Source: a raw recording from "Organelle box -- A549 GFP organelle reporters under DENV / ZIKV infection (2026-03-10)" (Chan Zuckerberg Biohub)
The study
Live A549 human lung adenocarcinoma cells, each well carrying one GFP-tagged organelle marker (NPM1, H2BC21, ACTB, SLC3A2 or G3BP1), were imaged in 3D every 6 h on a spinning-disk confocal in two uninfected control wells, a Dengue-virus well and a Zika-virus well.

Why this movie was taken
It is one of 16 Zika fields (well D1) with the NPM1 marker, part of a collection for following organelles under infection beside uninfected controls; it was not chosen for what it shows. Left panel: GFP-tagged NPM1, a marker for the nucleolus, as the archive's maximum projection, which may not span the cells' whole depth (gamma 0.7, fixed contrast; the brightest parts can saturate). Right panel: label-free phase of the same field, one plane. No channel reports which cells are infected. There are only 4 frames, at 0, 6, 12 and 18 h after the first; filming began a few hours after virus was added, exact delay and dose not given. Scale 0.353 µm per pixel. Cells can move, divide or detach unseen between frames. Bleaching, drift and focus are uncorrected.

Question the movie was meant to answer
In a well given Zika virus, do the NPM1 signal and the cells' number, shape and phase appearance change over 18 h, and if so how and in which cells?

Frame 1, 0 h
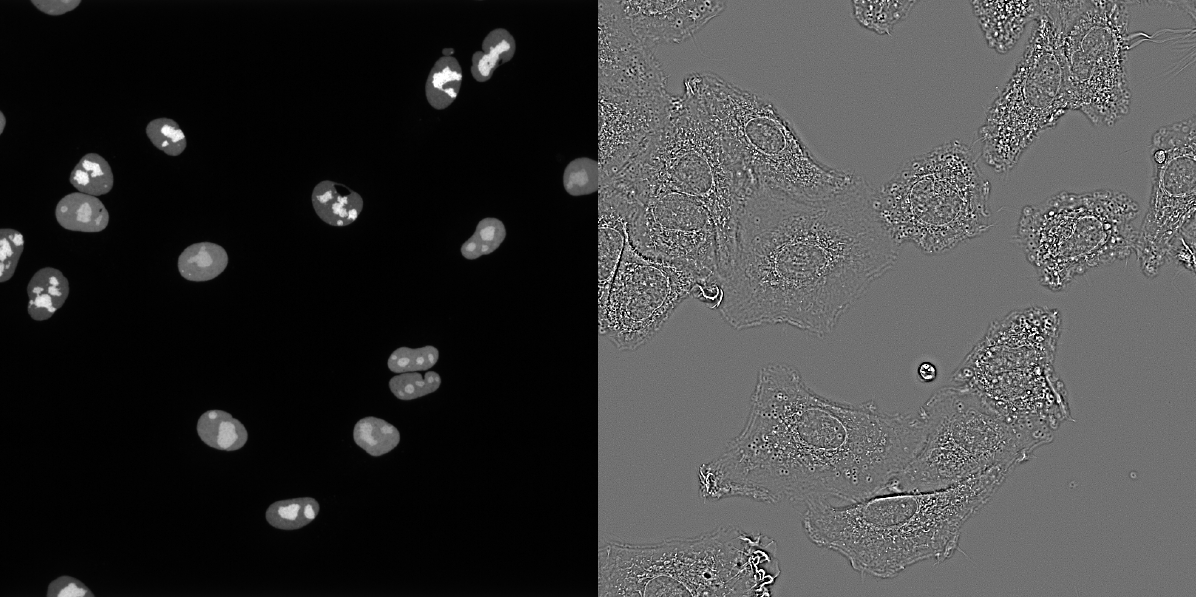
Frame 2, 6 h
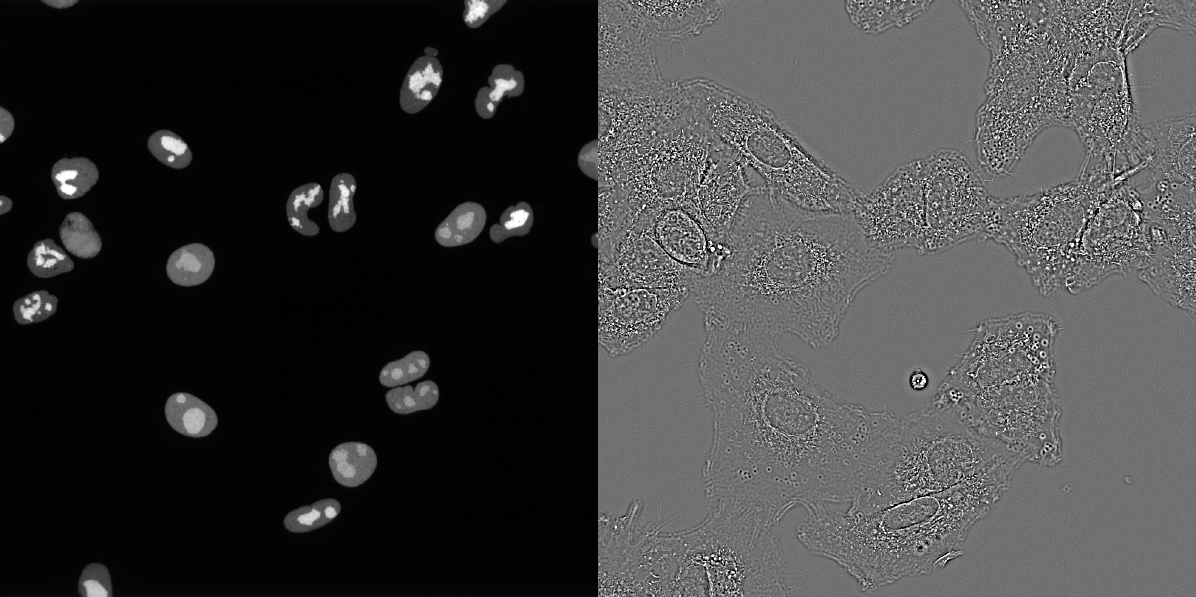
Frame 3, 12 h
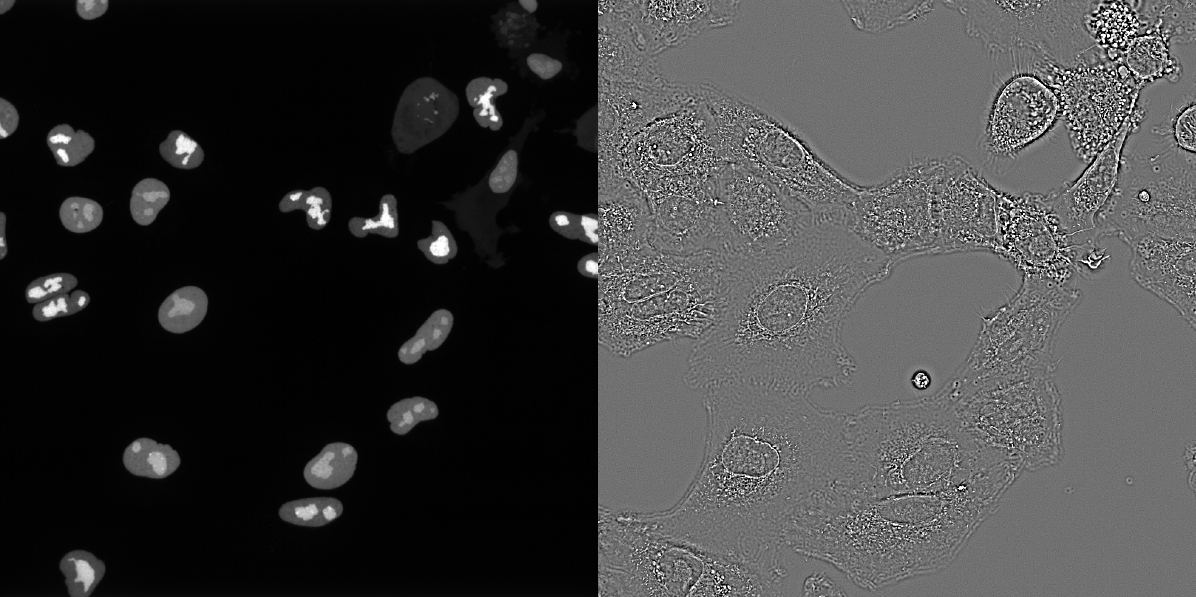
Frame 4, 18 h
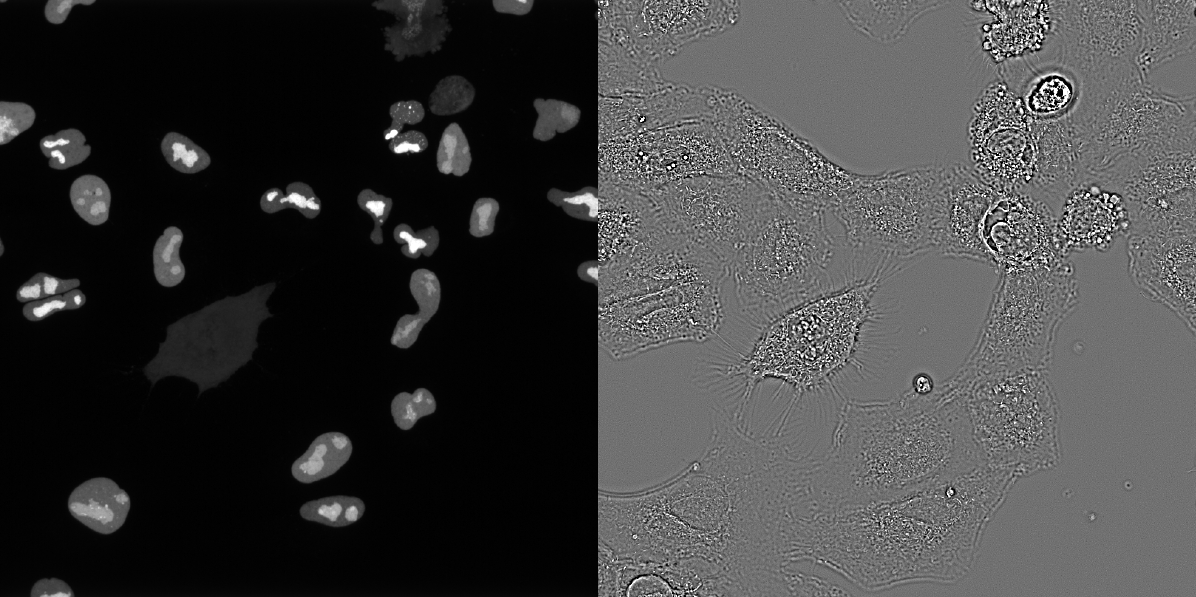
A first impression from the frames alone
Two NPM1 partitioning states with opposite nucleolar and nucleoplasmic levels, apparently kept through division. Seen: cells with the brightest nucleoli appear to have the dimmer nucleoplasm, and cells with weak nucleoli have the brighter nucleoplasm. Most traceable cells keep their class for 12-18 h, and probable sisters match. Established: NPM1 exchanges between nucleolus and nucleoplasm, and its retention depends on rRNA, partner proteins and oligomerisation. Inference: if reporter dosage alone differed, both compartments should rise together. The opposite pattern suggests a difference in partitioning, for example tagged alleles that assemble differently, a different ratio of tagged to untagged NPM1, or a lasting difference in ribosome-production state. This revises the reporter-dosage explanation in the notes and matters for any NPM1 infection readout.

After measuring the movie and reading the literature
Two lasting NPM1-GFP patterns in one reporter line
In one A549 reporter line, nuclei fall into two groups that share tagged NPM1 differently between nucleolus and nucleoplasm; none of 109 traced 6-hour steps changed group and both groups occur in uninfected cells, but the cause, most likely a mixture of reporter clones, was not tested.

What cannot be tested comes first: these are reduced-size maximum projections with no genotype, total-NPM1 stain, rRNA readout or FRAP. The cause of what follows is therefore inference.

NPM1 concentrates in the nucleolus while exchanging with the nucleoplasm. The first reader saw two kinds of nuclei with opposite distributions. In the main Zika field nucleolar and nucleoplasmic GFP anticorrelate (rho -0.60 over 69 nucleus-frames; frame 1 alone -0.72, n=15). Over six fields the ratio has two modes, near 1.9 and 4.7, with none of 384 nucleus-frames between 2.48 and 2.94; a ratio that needs no nucleolus mask gives the same class in 99%. The anticorrelation itself is significant only in the main field. What recurs is two classes, where both are common, with opposite medians.

The classes last. None of 109 six-hour links switches, against about 30 expected from random linking, but those are 109 of 248 possible links and only one low nucleus was followed automatically through all frames. Six probable divisions, chosen by eye, all give matching sisters. My automatic neighbour test first looked strong, but its pairs included repeats and halves of single lobed nuclei, so I withdraw it. Inheritance is suggestive, persistence is firmer.

Infection does not make the classes: 8 of 15 nuclei are low in frame 1 of an uninfected field. The low share runs from 1 of 75 nucleus-frames to 30 of 53 between fields, which suits clonal patches, though fields may overlap.

Could processing produce this? Gamma was undone, saturation is slight, black-point shifts leave the gap, and defocus lowers both compartments together. Projection can distort absolute levels and totals, but would hardly split nuclei of equal area into two stable groups.

Dosage of one reporter should move both compartments together. That holds within classes (rho 0.81 and 0.44) but reverses between class medians, so the reader's partitioning reading is supported in two dimensions. Equal total protein is not shown.

The likeliest cause is ordinary: a mixed population with two tagged forms or genotypes (about 60%). EGFP-B23.2, lacking the C-terminus, is known to spread into the nucleoplasm, and tag knock-in is often imprecise. The record does not say how the line was made. A lasting physiological state remains possible (about 15-17%): tagged nucleoli of low cells are slightly smaller and smoother, and phase contrast differs in the main field only.

The nearest work is the B23 variant study (PMC3902904); two persistent classes in one line were not found in my limited search. Practically, infection effects on NPM1 in these fields should be measured within class.

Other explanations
1. Lasting physiological or epigenetic nucleolar state with normal NPM1, about 17%. For: tagged nucleoli in low cells are smaller (area fraction 0.21 vs 0.26) and smoother (solidity 0.88 vs 0.84), and phase contrast of nucleoli is lower in the main field (4.0 vs 7.1, p=0.02). Against: empty gap, 0 switches; phase contrast shows no clear difference pooled (5.1 vs 5.6, p=0.09) or in frame 1 (p=0.91). Needed and not possible: nascent rRNA, total NPM1.
2. Same fusion, different tagged-to-untagged ratio, about 10%. Needed: genotype, total NPM1.
3. Contamination by another NPM1 reporter line, about 5%; same predictions as a mixed pool, not testable here.
4. Dosage of one reporter alone, about 3%. Predicts N and P rising together: seen within classes, reversed between class medians. 3D sums not available.
5. Cell cycle, about 2%. Against: equal nuclear area, both classes just after division, 0 switches.
6. Infection or stress, about 2%. Against: 8 of 15 low in an uninfected frame 1; reported stress release of NPM1 is acute.
7. Projection, focus, gamma or segmentation, about 1% for the existence of classes. The mask-free ratio gives the same classes.

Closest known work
NEAREST: PMC3902904 (passages read): in HeLa, transfected EGFP-B23.1 is mainly nucleolar, EGFP-B23.2 is in nucleoplasm and nucleolus and recovers faster (half-time 2.3 vs 5.5 s). Same: a tagged NPM1 form retained less well. Left as new: two discrete, persistent classes inside one reporter line, 0 of 109 links switching.
PMC8468273 (passages read): a C-terminal mutant without W288/W290 is cytoplasmic, and nucleoplasmic sparing nucleoli when export is blocked. Differs: AML mutant.
PMC5133708 (passages read): stress moves NPM1 to the nucleoplasm; cites W288/290A as nucleoplasmic. Differs: acute, induced.
PMC5838202 (passages read): nucleoplasmic and nucleolar NPM1 complexes in HeLa. Differs: biochemical, not cell classes.
PMC12075812 (passages read): imprecise repair in tag knock-in. Differs: no NPM1 classes.
PMC5827731, PMC4786410 (abstracts only): interactions that set NPM1 integration.

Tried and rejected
Close-pair concordance test: withdrawn, inflated by repeated pairs and split nuclei. Mitotic chromosome-coat signal as a second class marker: inconclusive, stages and lineages could not be matched. Phase contrast of nucleoli: significant in the main field only. Total NPM1-GFP from projections: depends on nucleolar height. Field-by-field N-P anticorrelation: significant only in the main field. Two last searches refused at the limit.

